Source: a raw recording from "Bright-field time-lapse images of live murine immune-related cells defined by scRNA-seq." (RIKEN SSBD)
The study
The depositors filmed single live mouse cells in bright field (Nikon Ti2-E, 20x objective), then isolated each with an automated cell picker and profiled it by single-cell RNA sequencing, which gave its type. One set covers three cell lines (T cell, leukemia, hematopoietic progenitor); the other covers primary CD4+ T, CD8+ T and B cells from blood.

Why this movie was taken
It is one of many recordings that pair a cell's appearance over time with its sequenced type; it was not chosen for an event. This cell was assigned to the leukemia line; the three lines were apparently imaged as a mixture (inferred from the file name). No treatment, stimulus or control is recorded; medium, temperature and substrate are unknown. Greyscale shows optical contrast, which depends on focus; there is no reporter. Single panel, one focal plane, 30 frames, 1 min apart, 0 to 29 min. The field is 32 x 32 µm, enlarged 4x to 0.08 µm per pixel, with fixed contrast and no frames dropped or averaged. The crop appears re-centred on the cell, so travel cannot be read and surrounding objects may shift artificially. Any other cell in view is of unknown type.

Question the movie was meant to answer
What do the shape, outline and internal texture of this leukemia-line cell look like over 29 min, and do they change?

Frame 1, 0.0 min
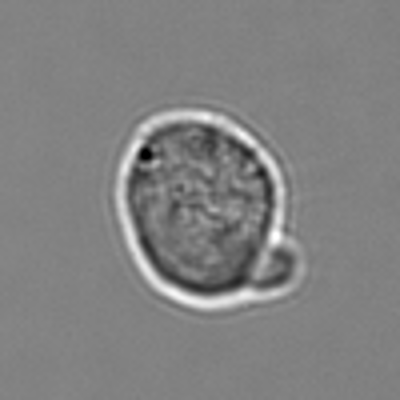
This is a single mouse leukemia-line cell, a blood-lineage cell that grows in suspension, with a large nucleus inside a shell of cytoplasm. Its outline is set by a contest between the actomyosin cortex, which pulls the membrane inward, and internal pressure, which pushes it out. Where the cortex weakens or lets go of the membrane, cytoplasm can push out a bleb, which a healthy cell typically retracts within a minute or two once actin and myosin rebuild beneath it. The recording asks how much shape and internal texture change in half an hour in a cell later typed by its RNA.

The cell now looks intact: its boundary is smooth and continuous, and the body is a slightly elongated oval of about 12 by 15 µm. Its interior is finely mottled, probably organelles overlying the nucleus, whose edge cannot be made out without a label. One compact, strongly refracting granule lies just under the membrane, possibly a lipid droplet or dense vesicle. At the opposite end, a rounded lobe about 4 µm across, with little internal structure, bulges from the flank. It is probably a bleb, because organelle-poor cytoplasm would look this smooth, but a uropod-like protrusion or an attached cell fragment is also possible. Whether it retracts, persists or moves should help separate these.

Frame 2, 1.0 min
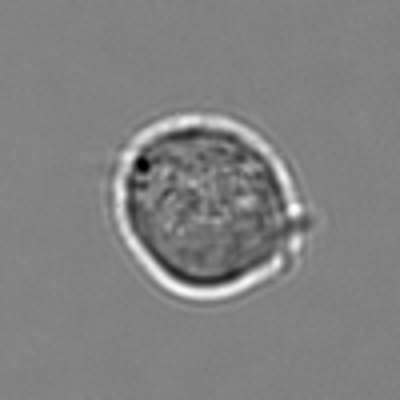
The cell has pulled in most of the lobe within one minute. That speed fits a bleb, probably retracted as an actomyosin cortex reassembled under its membrane and squeezed its cytoplasm back into the body. A lasting uropod or a passively attached fragment now looks less likely, although a fragment lost between frames cannot be ruled out. Small, irregular projections remain on that flank, perhaps membrane folded up as the bleb shrank, or a new protrusion starting.

The body has shortened and widened to a nearly round 13 µm, as expected if cortical tension evens out around the cell. The rim looks interrupted at the projections, but this need not mean rupture: local folding or defocus would break the halo, and the rest of the boundary and the interior keep their contrast. The granule stays under the membrane opposite, which argues against a large rotation hiding the lobe. The fine mottling has rearranged, probably from organelle movement and a slight tilt or focus change.

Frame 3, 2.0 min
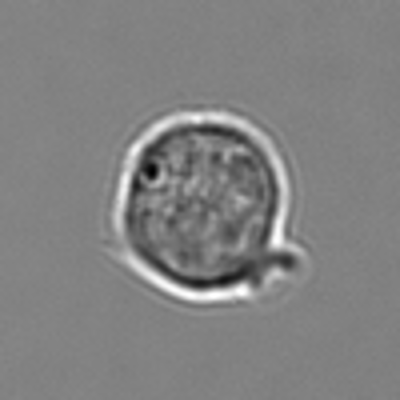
The cell keeps one flank active: where only irregular projections remained a minute ago, it now has a knob-ended finger about 3 µm long, with a shorter stub beside it. This narrow, branched form suits folded or actin-supported membrane better than a pressure-inflated bleb, though a bleb collapsing unevenly as its cortex contracts could also look like this. My earlier note leaned too far from a uropod: repeated activity on one flank reopens the possibility of a persistent rear-like pole, alongside a lastingly weak patch of cortex.

The protrusion sits about 20 degrees further around the edge while the granule keeps nearly the same bearing, so the whole cell has not simply turned in plane. Either the protrusive site shifted or a new projection formed beside the old. The body stays rounded, with a continuous rim elsewhere and mottled contents, so it shows no sign of swelling or lysis. The granule's new ring probably reflects a small change in depth.

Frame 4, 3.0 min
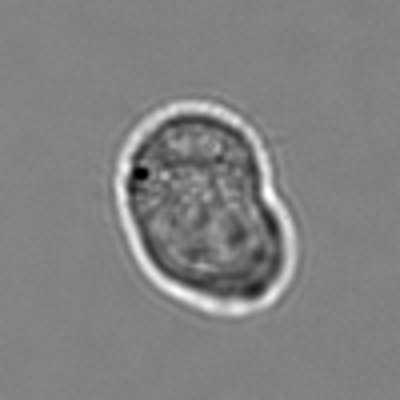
The cell has replaced its narrow finger and stub with a broad, smooth bulge on the same flank, and the whole body has stretched to about 16 by 11 µm. The bulge probably formed as cytoplasm pushed out where the cortex is weak. The finger's folded membrane may have been drawn flat to cover it, though the finger could have retracted separately. A dark, fairly featureless layer lies beneath the bulge's rim, outside a curved line that could be the edge of the nucleus or the old cortex; without a label these cannot be told apart.

A shallow notch marks where the bulge meets the rounder part of the cell. It lies on one side only, so it gives no support for a division furrow and may instead be cortex that still holds. The granule stays at the opposite edge, arguing against a large turn. Renewed protrusion on this flank strengthens the case for a persistently active side, and the continuous rim again argues against lysis.

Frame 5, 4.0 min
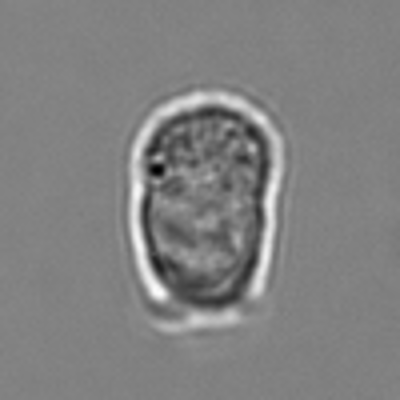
The cell has drawn its lopsided bulge into line with the body, forming a straighter capsule about 16 by 11 µm, and now extends a low-contrast, probably thin fringe from the active end. This fringe reaches roughly 2 µm past the dark body edge, and its broad, flat form suits an actin-driven sheet better than a round bleb, although a shallow or out-of-focus bleb could look similar. The rim breaks where the fringe joins, but the contents keep their contrast, so leakage is unlikely.

The contents look polarised: coarse granularity fills the end with the granule, while the half behind the fringe is smoother, perhaps because the nucleus lies there. Crawling leukocytes often carry the nucleus forward and organelles behind, so the active pole may be a leading edge rather than the rear-like pole I proposed; hidden travel leaves this untested. The notch has shallowed but now has a faint partner opposite, possibly a contractile waist; the unlike halves give little support for division.

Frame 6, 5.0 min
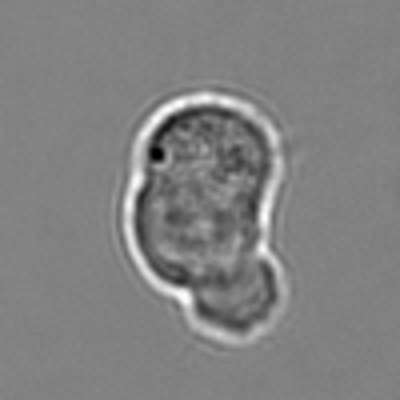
The cell has pushed a lobe about 7 µm wide and 5 µm long out of its active end, where a minute ago there was only a faint fringe. The main body has shortened from about 16 to 14 µm, so contraction there probably drove cytoplasm into the lobe. The lobe's smooth contents fit a large bleb, but its slightly angular rim could mean actin is already supporting it. I leaned towards an actin sheet for the fringe; an early bleb lying partly out of focus now seems at least as likely.

The old body edge no longer crosses the lobe's base as a sharp rim. A patchy dark band remains there, perhaps leftover cortex or the nuclear edge. The neck is wide, about 6 µm, and the lobe sits off-axis, so it looks like neither a detached fragment nor a dividing daughter. The granule and coarse texture stay at the opposite end, supporting lasting polarity. The continuous rim argues against lysis.

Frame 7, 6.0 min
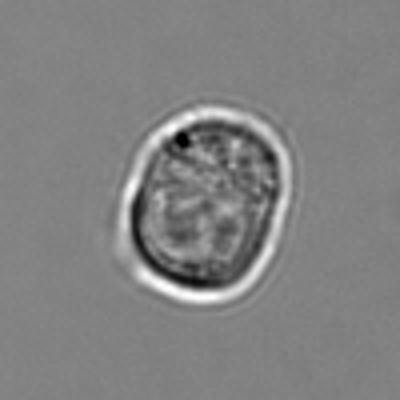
The cell has pulled its large lobe back in within a minute and recovered a smooth, compact oval of about 12 by 13.5 µm. The body broadened as the lobe vanished and no fragment lies nearby, so its contents probably flowed back as actomyosin contracted, though a lobe tilted out of focus could also look lost. This second quick retraction favours a bleb over a stable uropod, and the disappearance of the waist further weakens the case for division.

A smoother rounded region, partly bounded by a curved line, fills the formerly active half and is probably the nucleus. Its two dark patches, possibly nucleoli or dense chromatin, resemble a pair seen a minute ago and keep nearly the same orientation. The granule has meanwhile moved about 2 µm along the edge, so it probably shifted relative to the interior, or the cell tilted. A faint fringe outside the rim, roughly a quarter-turn from the lost lobe, may be a new thin protrusion or only defocus.

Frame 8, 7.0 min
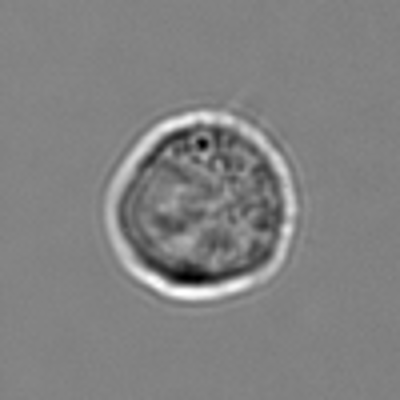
The cell has rounded further, to about 13 µm across, while one flank has broadened into a blunt bulge. This lies near the faint fringe of a minute ago, so the fringe may have been the start of this bulge, though defocus is still possible. A pale crescent about 1 µm wide, between the rim and a curved inner line, could be cytoplasm outside the nuclear edge, or a membrane lifted from older cortex.

The interior seems to have turned: the granule and the line joining the two presumed chromatin patches have both moved roughly 20–25° in the same direction, and the smooth region has swung toward the bulging flank. Nucleus and organelles probably moved together, by in-plane rotation or a slight roll. The thick dark rim layer did not follow, so the edge is being remodelled separately or its contrast reflects changing height. The granule now sits inside the edge with a ring, suggesting a depth change. A faint line beyond the granule-side rim might be a thin tether, but is too weak to identify.

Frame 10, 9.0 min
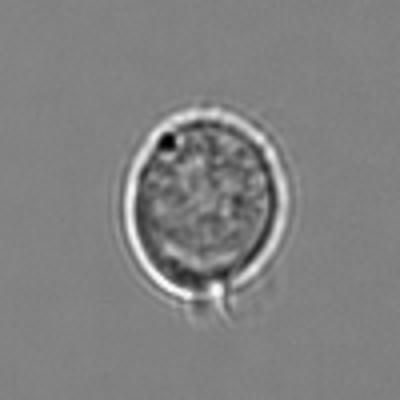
The cell has returned its protrusive activity to the pole roughly opposite the granule, while the blunt bulge on its side has flattened away. Within a minute the former pole pushed out a small, blunt bump with a thin line beside it. A minute later the bump has been replaced by a bright knob and short projections reaching about 2 µm beyond an interrupted rim. This resembles the state after the first lobe shrank, so cortical contraction probably drew the bump in and left folded membrane or retraction fibres; actin-driven filopodia could look similar.

The body has narrowed to about 11.5 by 13.5 µm, with contrast preserved, so the broken rim does not suggest lysis. A pale arc now separates a dark, mottled cap at this pole from the interior, perhaps cytoplasm beyond the nuclear edge. The granule swung about 35° along the edge, mostly in the first minute, without the pole following, so pole and contents can move separately. The presumed chromatin patches can no longer be followed, which weakens that identification.

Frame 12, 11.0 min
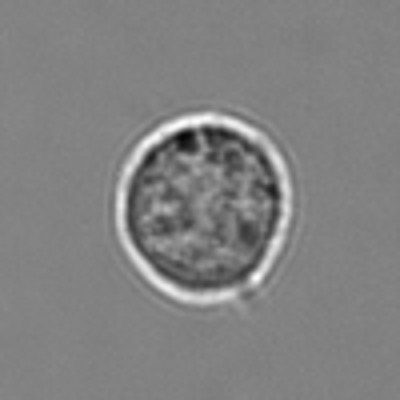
The cell has completed another protrusion and retraction cycle. Within a minute of the knob stage it pushed out a pale lobe about 5 µm wide and 3 µm long; a minute later the lobe was gone and the body had rounded to about 12.5 by 13 µm. The lobe's thin rim, smooth contents and the dark curved line across its base fit a bleb lifting off older cortex, though that line could be the nuclear edge. Renewed actomyosin contraction probably returned its cytoplasm to the body.

The membrane is now smooth where the lobe was. A bright bead and a spike about 1 µm long sit roughly 50° around the edge instead, while the granule barely moved over that minute. This weakens my reading of such projections as folds left by retraction; they may be separate, actin-supported structures, or the lobe collapsed unevenly. The active site therefore wanders within one side. Coarser mottling and a blurred granule suggest some tilt or depth change; nothing suggests lysis.

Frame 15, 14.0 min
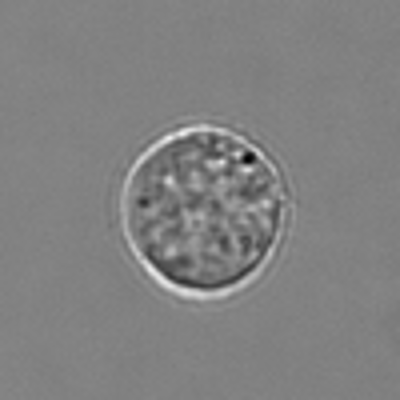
The cell has become quieter: no large lobe appears in this interval, although one could form and retract between frames. By 12 min the flank that carried the bead and spike had smoothed into a flat facet, perhaps where the cortex contracted locally. A minute later the cell had rounded, and it now measures about 12 by 12.5 µm, as expected if cortical tension has evened out. A bead reappeared near the former spike at 13 min but is gone now, and only a tiny irregularity remains elsewhere on the rim. The membrane remains restless, so this may be a pause rather than the end of blebbing.

The contents are still moving. The granule sharpened, then swung about 35° along the edge in the last minute, while a second, smaller dark granule appeared about 1.5 µm inside the rim on the other side of the cell. The halo has thinned almost all the way round and the mottling has become finer-grained. A change in the cell's height or the focus would explain both, so the finer grain and the second granule need not mean that organelles have rearranged. Rolling alone may move the large granule, so active transport is unproven. Nothing suggests swelling or lysis.

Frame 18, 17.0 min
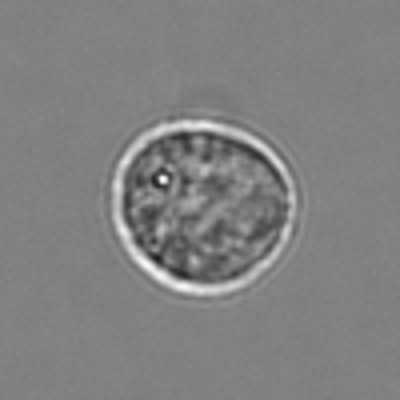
The cell's contents now shift fast, but the outline does not turn with them. From 15 to 17 min the granule swings about 100° along the edge, roughly 50° each minute, while the mottling shows no matching rotation. The granule's switch from dark to bright suggests a depth change, so rolling of the interior or of the whole cell out of the focal plane fits better than a simple turn in plane. Drag by flowing cytoplasm is also possible.

At 15 min the cell swelled one flank over a pale crescent, probably a shallow bleb. It had nearly rounded by 16 min, though that flank kept a thinner rim, and now it tapers slightly on the same side, to about 12 by 13 µm. The active flank therefore kept its place while the granule travelled, as expected if cortical behaviour and granule position are only loosely linked.

A faint, blurred body outside the rim moves round the same way by a similar angle, staying 8–9 µm from the cell centre. It could be an out-of-focus bleb, a tethered fragment, or drifting debris whose apparent path is altered by re-centring on the cell. It is not good evidence that the whole cell turned. The contents remain contrasted, with no sign of lysis.

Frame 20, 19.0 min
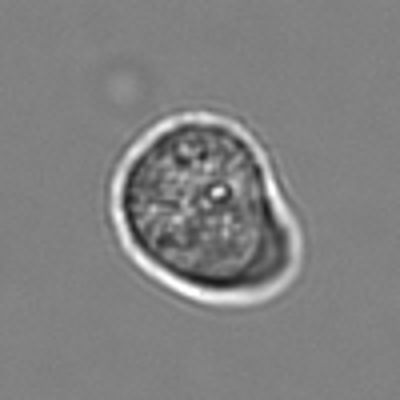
The cell has resumed large-scale blebbing after several quieter minutes. At 18 min it was nearly round, with one flattened flank and slight fullness beside it; within the next minute a broad lobe pushed out there by about 2 µm, stretching the cell to roughly 15 µm. Cortical contraction elsewhere probably raised the pressure that drove cytoplasm into it. A curved line continues the body's rounded outline across the lobe's base, keeping the coarse texture inside and smooth contents outside. This favours old cortex that the membrane has left, with organelles held behind it, though the nuclear edge could look similar. The concave flank is one-sided, so division remains unsupported.

A bright granule, probably the large one that was indistinct at 18 min, now lies nearer the cell's middle, as expected if the cell rolled and carried it above or below the nucleus. Because it was lost for a minute, its identity is less certain from here.

The blurred body outside has moved away, from about 10 to 12 µm from the cell centre, and slightly reversed its circling. Firm attachment now looks unlikely; separate debris, with the view re-centred as the cell moves, fits better.

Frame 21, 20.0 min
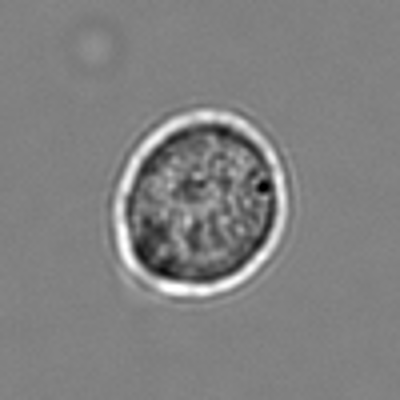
The cell has retracted its broad lobe within a minute and rounded to about 12 by 13 µm, with a smooth rim where the lobe stood. The lobe was absent at 18 min, so its whole life was under two minutes, fitting a bleb whose new actomyosin cortex squeezed the cytoplasm back, although tilt could hide a remnant. In other blebbing cells, expansion lasts about 10–30 s and retraction 1–2 min (PMC4632591). The line across the lobe's base is gone too. Old cortex rejoined or taken apart as the membrane returned would explain that, but a nuclear edge now pressed close to the rim would also be hard to see.

The large granule lies nearly 4 µm from its last position, just beneath the membrane, and has turned from bright to dark. That suggests it also changed depth, probably by rolling of the cell or its contents as cytoplasm flowed back; active transport remains possible. A dark, patchy zone has appeared under a slightly flattened stretch of rim about a quarter-turn from the lost lobe, perhaps a shifted cytoplasmic cap. The continuous rim and contrasted interior give no sign of lysis.

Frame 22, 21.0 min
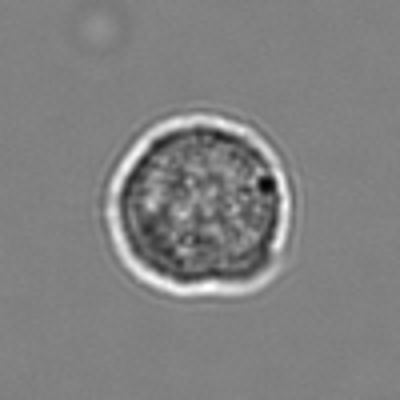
The cell is starting another small protrusion where its broad lobe stood two minutes ago, after a minute in which that stretch of rim was smooth. A shoulder about 5 µm wide now bulges roughly 1 µm there, set off by a shallow notch on each side. Cytoplasm has probably pushed the membrane out between two stretches of cortex that still hold. The repeat at nearly the same bearing suggests that this side of the cortex yields easily, though a roll between the two events could have brought different cortex there. A dark curved line runs inside the shoulder, perhaps old cortex left behind, though displaced organelles or the nuclear edge could look similar. The halo is dim and stepped at the granule-side notch, suggesting a fold or height difference rather than rupture, since the contents keep their contrast.

The granule, about 60° further round the edge, has barely moved, so the shoulder is local remodelling rather than an existing bulge turned into view. Elsewhere the flattened stretch has rounded out and its dark zone has faded, leaving a body about 12.5 µm across. That zone was therefore transient, whether a shifted cytoplasmic cap or an effect of tilt. The two notches are not opposite each other, so they do not suggest division.

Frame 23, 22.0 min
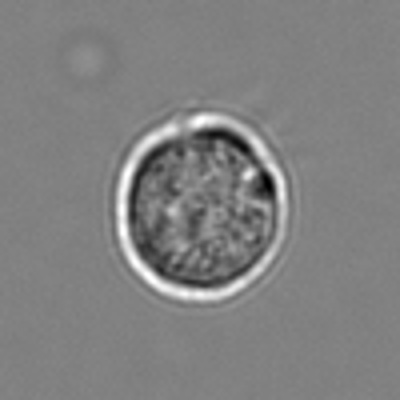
The cell has drawn in its small shoulder within a minute, leaving a smooth rim there, and has shifted its activity to the other side of the granule. The shoulder's short life fits a bleb pulled back by its new actomyosin cortex before it grew into a lobe. A broad, shallow bulge, about 7 µm across, now lies between a sharp step in the rim and a slight dent near the granule. A thick dark layer lines it, probably a cap of cytoplasm pushing out where the cortex yields. Very faint streaks outside it may be thin projections, but are too weak to identify.

The granule keeps its bearing, so simple in-plane turning of the old shoulder is unlikely. It has blurred into a dark wedge beside a new bright spot, however, so tilt or a depth change may exaggerate the bulge. The body, about 12 by 12.5 µm, remains compact and its texture contrasted; the stepped rim more likely marks a fold than rupture.

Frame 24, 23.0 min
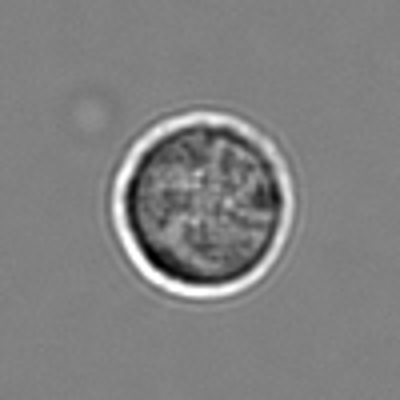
The cell has drawn in the broad bulge within a minute and now forms an almost circular body about 12.5 µm across, as expected when actomyosin tension evens out around the cortex. The step in its rim has closed into a continuous boundary, with only slight waviness left there, and the contents keep their contrast. This supports my reading of the step as a fold or height difference rather than a rupture.

The interior has rearranged more than the outline. A thick dark crescent now lines the membrane roughly opposite the lost bulge, bordered inward by a paler curved band. It may be cytoplasm gathered beside a shifted nucleus, perhaps displaced as the bulge emptied, but a tilt could thicken the rim in the same way. The dark wedge that probably marks the granule has moved only about 10° along the edge and has faded and split, while the bright spot beside it can no longer be followed, so some roll or depth change is likely. Rounding has followed most earlier retractions, so this may be another brief pause.

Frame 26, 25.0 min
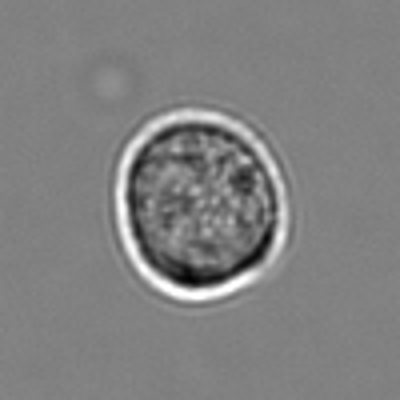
The cell is still reshaping its cortex, but only gently. At 24 min it stretched about 13 by 12 µm, with a slight fullness beside the granule; a minute later that side has flattened and the long axis lies roughly crosswise, about 12 by 13 µm. Uneven actomyosin tension probably pushes cytoplasm from one side to another without the membrane visibly leaving its cortex, although a lobe could have come and gone between frames. Near the end away from the granule, a flat to slightly concave stretch now meets a blunt corner, perhaps a locally contracted patch or the base of another bulge.

The dark layer that lined one flank has thinned and now lies thickest around this corner and end. The granule, broader and darker, has moved about 25° in the same direction and about 1.5 µm inward. Unequal shifts favour rolling or internal flow over simple in-plane turning. The blurred outside body drifts the other way, further suggesting it is separate. The continuous rim and contrasted contents show no sign of lysis.

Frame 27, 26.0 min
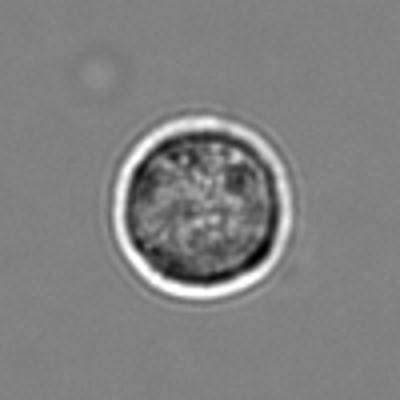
The cell has evened out its cortex again, relaxing from an oval of about 12 by 13 µm to an almost circular body about 12 µm across. The flat stretch has filled out and the blunt corner beside it has disappeared without a visible lobe growing there. My suggestion that this was the base of another bulge therefore loses support. A briefly contracted patch that let go fits better, although a small bulge could have come and gone between frames.

The granule keeps nearly the same position but looks paler and more diffuse. Small dark spots around a bright centre now stand out under the membrane about a quarter-turn away, perhaps vesicles brought into focus by slight tilt or internal flow. The dark layer is still thickest near the lost corner, so its contents or thickness there did not even out with the outline. The outside body drifts about 1 µm further off, again favouring debris. The rim remains continuous, with no sign of lysis.

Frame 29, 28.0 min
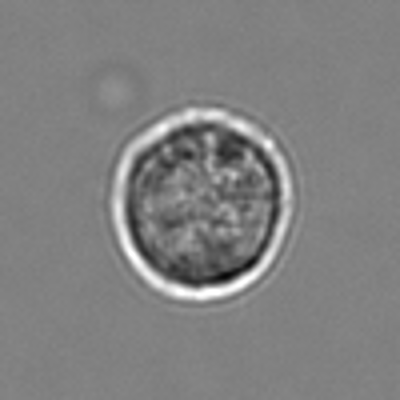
The cell keeps making small cortical adjustments without a visible large bleb. By 27 min it had stretched to about 13 by 12 µm, and its rim was stepped, with short, faint projections at the end opposite the small dark spots. Both features vanished within a minute, so they were probably a brief membrane fold or thin protrusions, perhaps left by a small bleb that came and went between frames. A flat facet about 5 µm long, ending in a blunt corner, now lies beside the dark spots, probably from local actomyosin contraction. A tiny bead marks the rim on the granule side, resembling the earlier short-lived beads.

The diffuse patch that probably marks the granule has moved about 25° toward the dark spots, while they shifted little. Internal flow or rolling fits this better than in-plane turning of the whole cell. The outside body has come about 2 µm closer, so its earlier retreat was not steady; it still looks like separate debris. The contrasted contents argue against lysis.

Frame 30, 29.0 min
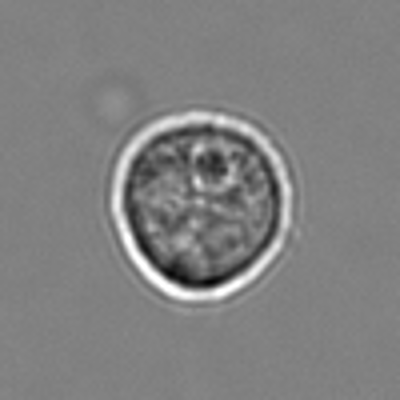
The cell ends the recording still intact and gently reshaping its cortex. The facet beside the dark spots has rounded out and the tiny bead has gone, while the opposite flank has straightened over about 6 µm, leaving a slightly tapered end. Local actomyosin contraction probably eased in one place and strengthened in another. A faint speck outside the new facet's corner could be a fine projection, but is too weak to identify.

The patch that probably marks the granule has moved nearly 2 µm, mostly inward, and now resolves into several dark spots in a pale-bordered cluster almost 3 µm wide. It may be grouped vesicles rather than the single granule I described, although focus could alter its appearance. The thick dark layer at the far end shifted in the opposite angular sense, favouring internal flow or rolling over in-plane turning.

Over 29 min, the cell repeatedly formed and withdrew bleb-like lobes, with smaller changes later and no visible division or lysis.

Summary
This leukemia-line cell is shaped by an actomyosin cortex acting against internal pressure. Where the cortex yields, cytoplasm can push the membrane out; renewed contraction can return it. Neither cortex nor pressure was measured, so this mechanism is inferred from shape and speed. The speed fits: in other cells blebs expand in about 10–30 s and retract over 1–2 min (PMC4632591).

The cell started as an oval with one lobe, mostly withdrawn by 1 min. It stretched to about 16 µm at 3–4 min, put out a lobe about 7 µm wide at 5 min and recovered a compact oval by 6 min. A smaller lobe came and went at 10–11 min. Activity was then mostly modest until a broad lobe appeared at 19 min and vanished by 20 min. Lower bulges followed at 21 and 22 min. From 23 min the cell stayed near 12–13 µm across, with only facets, corners and small projections changing.

The granule and mottling moved throughout, through rolling, internal flow or both. No division or lysis was visible.

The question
The movie answers the descriptive question clearly for outline and partly for texture. The cell is a rounded body with a mostly smooth, continuous rim, repeatedly distorted by lobes: 0, 5, 10 and 19 min show them, and 1, 6, 11 and 20 min their loss. The round form at 14 min and the low bulge at 22 min show the range; 23–29 min show gentler reshaping.

The interior starts with fine, low-contrast mottling, is coarsest around 4–7 min, is fine-grained but more contrasted at 14–19 min, and ends coarser than it began. The halo thins at 14–16 min, so part of this is height or focus, and one focal plane cannot separate that from reorganisation.

Roundness is not a reliable mark of this line. Of three other leukemia-line cells in the set, two stayed elongated with ruffled or knobbed ends and one rounded up but put out sheets and spikes, while the one T-line and one progenitor cell examined were mostly round. So few cells cannot show which features are typical.

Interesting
1. The cell's larger lobes, and the 21 min shoulder, all arose within one arc of roughly 80° in the field (0, 3, 5, 10, 19 and 21 min), although the granule wandered through more than 130°. The 7, 15 and 22 min bulges lay outside it. This may be a persistent weak or front-like side of the cortex that does not follow the granule; repeated rolling could instead have brought different cortex there. I am fairly confident of the positions and unsure of the cause. Labelled myosin, ezrin and centrosome in three dimensions would test this.

2. The cell's lobes at 10 and 19 min had smooth contents and a curved line across the base, as if old cortex held organelles back. I am fairly confident these are blebs, less so about the line. Actin, membrane and nuclear labels imaged every few seconds would identify it; myosin inhibition should reduce lobes if contraction drives them.

3. The compact granule at 0 min may be the same structure as the clustered spots at 29 min, implying dispersal or a vesicle group seen at another focus. Confidence is low: it could not be made out at 18 min and became diffuse from 22 min. Lipid-droplet and lysosome dyes with z-stacks would distinguish these.

